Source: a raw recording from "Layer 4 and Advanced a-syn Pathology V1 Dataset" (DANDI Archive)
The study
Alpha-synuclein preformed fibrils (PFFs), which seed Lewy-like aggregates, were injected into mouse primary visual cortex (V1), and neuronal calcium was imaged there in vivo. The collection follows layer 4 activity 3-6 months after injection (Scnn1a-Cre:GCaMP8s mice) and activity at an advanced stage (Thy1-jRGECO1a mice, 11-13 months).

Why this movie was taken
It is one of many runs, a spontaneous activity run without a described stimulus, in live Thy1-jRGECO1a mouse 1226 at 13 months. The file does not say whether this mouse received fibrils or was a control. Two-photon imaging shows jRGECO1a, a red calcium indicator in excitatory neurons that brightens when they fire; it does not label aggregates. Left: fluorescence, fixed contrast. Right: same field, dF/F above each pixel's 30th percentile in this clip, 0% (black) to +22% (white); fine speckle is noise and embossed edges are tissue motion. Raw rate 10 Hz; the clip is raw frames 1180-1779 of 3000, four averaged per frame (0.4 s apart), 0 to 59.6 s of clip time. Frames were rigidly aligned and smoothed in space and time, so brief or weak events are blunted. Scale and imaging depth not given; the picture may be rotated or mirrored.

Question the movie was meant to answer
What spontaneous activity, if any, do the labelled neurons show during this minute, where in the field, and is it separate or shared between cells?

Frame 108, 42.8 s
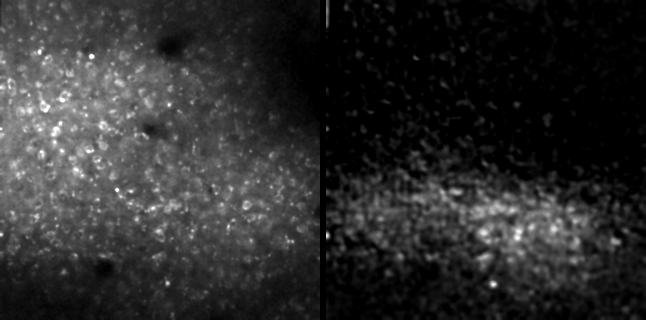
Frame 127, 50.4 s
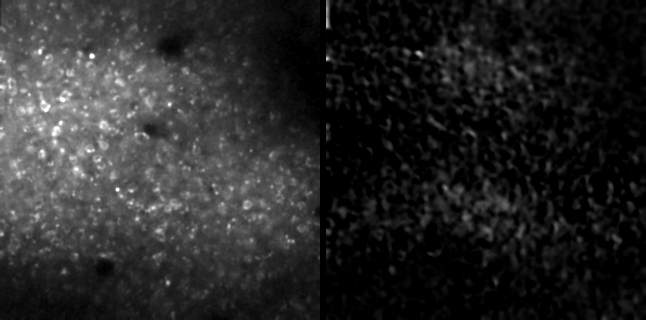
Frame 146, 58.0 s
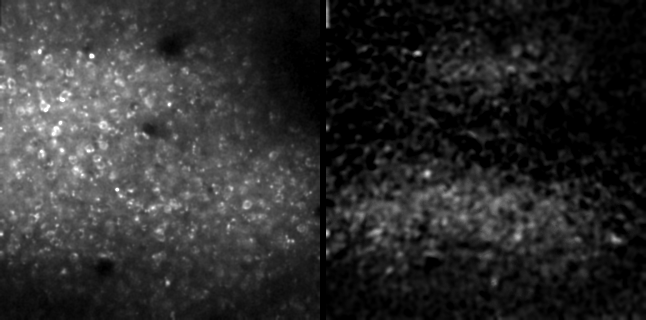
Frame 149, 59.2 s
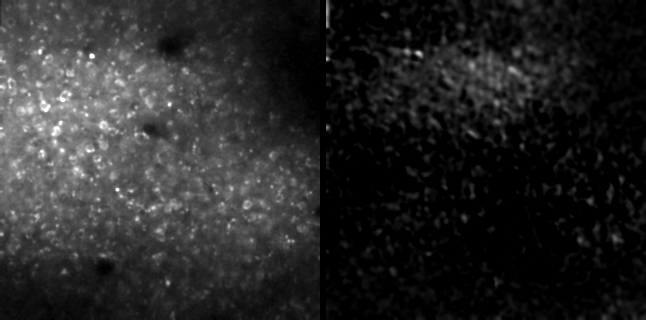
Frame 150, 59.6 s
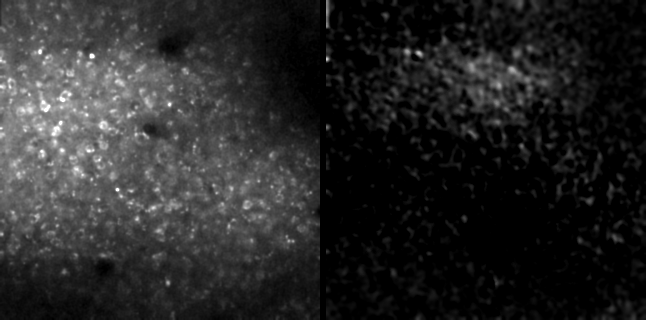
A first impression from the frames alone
One neuron gives a slow, nearly symmetric ramp lasting several seconds while nearby neuropil is near baseline. Frames: the spot is absent at 52.8 s, appears at 54.0 s, is near 20% at 54.4 s, peaks near 43% at 56.0 s, is at half height by 58.0 s and gone by 58.8-59.2 s. It keeps its place and has no dark partner edge. At 54.4 s the tissue beside it is dark, and the nearby band is raised both before the spot exists and as it fades, so the spot does not follow its neuropil. Established knowledge: jRGECO1a falls to half within about 0.2 s in other Thy1-jRGECO1a mice (PMC6181368), and one burst should rise fast and decay faster than this. Inference: the firing rate ramped up and then down over about 4 s. That could be a prolonged depolarised state, a pathological hyperactive episode, or slow calcium handling in a stressed cell. The compact size also allows a non-firing source, such as a thick process or a bright structure drifting through focus.

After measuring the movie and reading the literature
One neuron brightens alone for about four seconds
Once in a minute of recording, one small cell-sized spot in mouse visual cortex brightened by nearly half and faded again over about five seconds while its surroundings stayed almost level; this probably reflects several seconds of ordinary firing, but that cause was not tested.

What could not be tested comes first. The raw 10 Hz trace, spikes, behaviour, axial position and treatment are missing, so any cause is inferred. The finding rests on one event at one spot.

The event is real. With display gamma undone and the local ring subtracted, the spot rises from baseline at 53.6 s to 48% at 56.0 s and is back at 2% by 59.6 s. In frames 1-130 it never exceeded 4.2%; the ring stayed below 3.5% during the event. Half-height lasts 3.0 s, 1.2 s before the peak and 1.8 s after, so "nearly symmetric" is fair but approximate.

Movement is unlikely. Shifts stayed within the earlier range, five of six tested frames had matched earlier frames with a dark spot, and sham shifts of two pixels change the spot by at most 6%. Some signs go the other way: brightness correlates 0.74 with sideways shift during the event, though the shift is tiny, and the centre creeps one pixel and back. The pictures show a crescent with a fainter lobe filling in near the peak. That suits a partly sectioned soma; a dendrite or second structure remains possible.

The clip's averaging did not create the length: a brief burst would last two or three frames at half height, against eight here. It could have merged bursts and made the profile look smooth. A smooth curve explains 98% of the variance. What remains exceeds every smooth surrogate unless noise is doubled, when 3% reach it. The early shoulder is a plateau in most parts of the spot; the late one is not clear.

Such length is uncommon: 4 of 55 compact events in six movies, this one and three in mouse 1223. Two of those three are at cell bodies, one a clear ring, and reach about 90% with several peaks. They show that sustained episodes occur, but are larger and flat-topped, so they do not duplicate this one. The same spot was silent in a grating run of the same field.

Disease explanations gain no support. Slow clearance should spare the rise, which is slow. The nearest fibril study found more and larger transients but unchanged kinetics (PMC8643497). Published Thy1-jRGECO1a half-decay is 110-180 ms, so calcium was probably replenished for seconds. Healthy V1 cells can follow running in darkness, a possible ordinary trigger.

I conclude: a genuine local calcium episode (85%), most likely an ordinary multi-second firing run (65%). "Slow" is supported; a smooth ramp and pathology are unproven. The excerpt is one minute of five, so frequency is unknown.

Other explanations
Percentages for cause and for source overlap.

1. Smooth firing-rate ramp (about 10%). Smooth curve R2 0.979. Against: residual kinks. The 4-frame averaging hides the difference.

2. Slow calcium handling in a stressed cell (about 7%). For: long event, fall somewhat slower than rise. Against: the rise is also slow; unchanged kinetics in one fibril study (PMC8643497), whose authors warn that GCaMP6s may miss small changes and cite slower decay in a transgenic. n=1; not excluded.

3. Pathological hyperactivity or prolonged depolarisation (about 8%). For: amplitude, isolation; fibril mice show more and larger transients (PMC8643497). Against: one event in two minutes of this field; treatment unknown. Not testable here.

4. Dendrite, or two overlapping structures (about 20%, source only). For: crescent, centre creep, late lower-left lobe, area 22 px against 62 px for the clearest ring cell. Against: area within the range of other active spots; both lobes rise and fall together within noise.

5. Motion, focus or a drifting particle (about 4%). For: r=0.74 with x-shift, 1-px creep. Against: sham shifts, matched frames, unchanged neighbours. Axial motion and a particle were tested only indirectly.

6. Neuropil bleed-through (under 2%): annulus at most 3.4%.

7. Display or smoothing artefact (under 2%) for existence; smoothing may well account for the apparent smoothness.

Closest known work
Nearest opened: PMC8643497 (passages). Same: single-cell cortical calcium months after fibril seeding; more frequent and larger transients, more whisking-responsive cells, unchanged transient kinetics. Differs: S1, striatal injection, GCaMP6s; the passages read do not describe isolated multi-second events. What is left as new: only one such event in one V1 cell of unknown treatment.

PMC6181368 (opened, passages): Thy1-jRGECO1a V1 half-decay 110-180 ms by line. Supports the first reader's kinetic premise. Differs: anaesthetised grating responses; line of the present mice unknown.

PMC5030095 (opened, passages): healthy awake V1, GCaMP6f; 28% of excitatory cells locomotion-responsive in darkness. Makes a state-linked cause plausible. I did not read event durations there, and behaviour is missing here.

PMC6974354 and PMC5686812: abstracts only; neither tests this.

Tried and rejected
The saturated right panel was replaced by the linearised left panel. Two-component decomposition partly picked up baseline structure, so two cells are not claimed. Burst deconvolution fits with any decay constant tried, so it is not used as proof. The first event scan was dominated by motion-sensitive edge pixels and was replaced by a noise-normalised scan. After review I added split-spot, smooth-surrogate and looser-threshold tests: they weakened the late shoulder and the match to mouse 1223, and I lowered the firing-run likelihood from 75% to 65%. Mice were not compared by rate: fields, contrast and noise differ, and treatment is unknown.

